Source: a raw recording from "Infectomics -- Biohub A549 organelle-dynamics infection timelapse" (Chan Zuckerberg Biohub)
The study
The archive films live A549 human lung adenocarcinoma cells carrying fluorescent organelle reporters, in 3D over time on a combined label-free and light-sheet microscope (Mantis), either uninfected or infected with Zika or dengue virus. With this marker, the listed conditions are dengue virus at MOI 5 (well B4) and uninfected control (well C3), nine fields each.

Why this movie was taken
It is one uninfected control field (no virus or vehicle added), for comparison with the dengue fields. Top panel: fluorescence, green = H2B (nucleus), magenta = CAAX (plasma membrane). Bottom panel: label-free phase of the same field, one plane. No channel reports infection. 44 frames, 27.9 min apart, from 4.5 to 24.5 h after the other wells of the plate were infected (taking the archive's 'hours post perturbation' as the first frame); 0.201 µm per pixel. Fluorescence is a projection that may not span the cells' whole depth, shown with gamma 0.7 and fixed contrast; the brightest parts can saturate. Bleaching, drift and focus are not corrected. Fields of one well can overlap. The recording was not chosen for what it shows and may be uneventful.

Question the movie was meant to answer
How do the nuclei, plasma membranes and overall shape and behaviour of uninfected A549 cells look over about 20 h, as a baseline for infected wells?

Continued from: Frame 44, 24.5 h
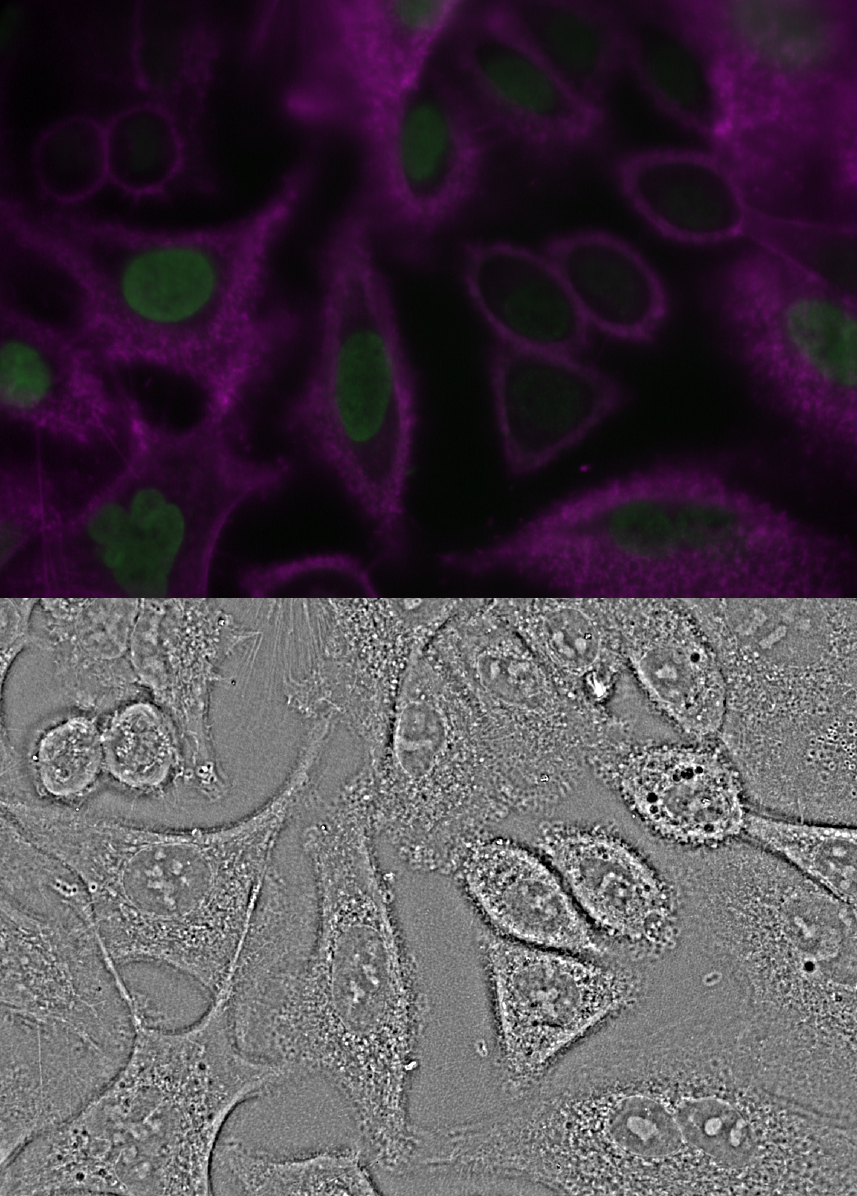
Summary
Uninfected A549 cells form a loose, shifting sheet shaped by migration, variable adhesion and division. Membrane ruffles probe open ground, rears detach leaving retraction fibres, and dividing cells round up, split and respread. The notched cell retracted its process at 5.0 h, met and left neighbours by 8.7 h, travelled about 50 µm in 84 minutes into a cleft at 11.0 h, and had probably reached the field edge by 13.8 h. The bright-nucleus cell extended and withdrew lamellae, but became a spindle by 24.5 h. The compact trio kept its neighbours throughout, though its cells ended narrower.

One mitosis ran from probable prophase at 5.0 h through condensed chromosomes at 5.4 h to separated chromatin at 5.9 h, and nucleoli had returned by 6.8 h. I saw no further division until 14.7 h; then six clear divisions, one with only a single daughter in view, and one probable one followed by 24.5 h. Most nuclei stayed smooth ovals, and I saw no clear death. Late on, several cells narrowed and local gaps opened, although open ground did not grow overall, so the control itself changes with time.

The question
The movie answers it clearly for this field, but only partly as a baseline for the well. Normal behaviour includes smooth interphase nuclei with nucleoli (4.5, 9.2 h), ruffling and fast crawling at roughly 15–20 µm per 28 minutes (9.2–11.0 h), completed divisions (5.4–6.8, 14.7–19.4, 24.0–24.5 h), and late narrowing and local gaps (24.5 h). Each rounded cell whose outcome was visible became daughters within about an hour. Rounding, retraction fibres, lobed or paired nuclei and vacuoles therefore cannot alone indicate dengue; rounding that lasts for hours with blebbing would be outside this baseline. One dengue field checked for contrast does hold such blebbing bodies from about 21 h, but one field cannot assign them to the virus.

H2B and CAAX dim across almost the whole field. In one tracked nucleus that never divided, H2B fell about tenfold by 9.6 h and more slowly after, and other fields, infected or not, dim in a similar early course. This is probably bleaching, so falling intensity cannot be read as lost chromatin or membrane. One field cannot give rates, and this movie shows no infected cells; the nine fields per condition would need comparison at matched times.

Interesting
1. The lobed nucleus stays abnormal but changes shape: folded at 9.2 h, heart-shaped at 16.6 h, about a quarter smaller in projection and smoother at 22.2 h while its cell was contracted, broad and deeply lobed at 24.5 h. This could mean a weak lamina, excess DNA or cytoskeletal squeezing. I am confident of the shape change, not its cause. Lamin A/C staining, DNA measurement and actomyosin or microtubule inhibition would separate these.

2. Neighbouring cells differ in cohesion: the notched cell repeatedly breaks contacts while the trio stays together. Cadherin levels, recent kinship or migratory state could explain this; in neural crest, cells forced to express E-cadherin stay together after collision instead of separating (PMC4761371). The contrast is clear, but involves few cells. Lineage tracking, then E-cadherin and vimentin staining of the same cells, would test it.

3. Dark inclusions enlarge in uninfected cells, mostly clearing from the lower trio cell by 24.5 h but still growing in the row cell. They are dark where dense nucleoli look bright, which favours fluid-filled vacuoles such as swollen endosomes or macropinosomes over lipid droplets, although one phase plane can mislead. Imaging stress or spent medium could drive them. Their presence is fairly sure, their identity unknown. Fluid-uptake, lysosome and lipid dyes, plus unilluminated and fresh-medium controls, would help.

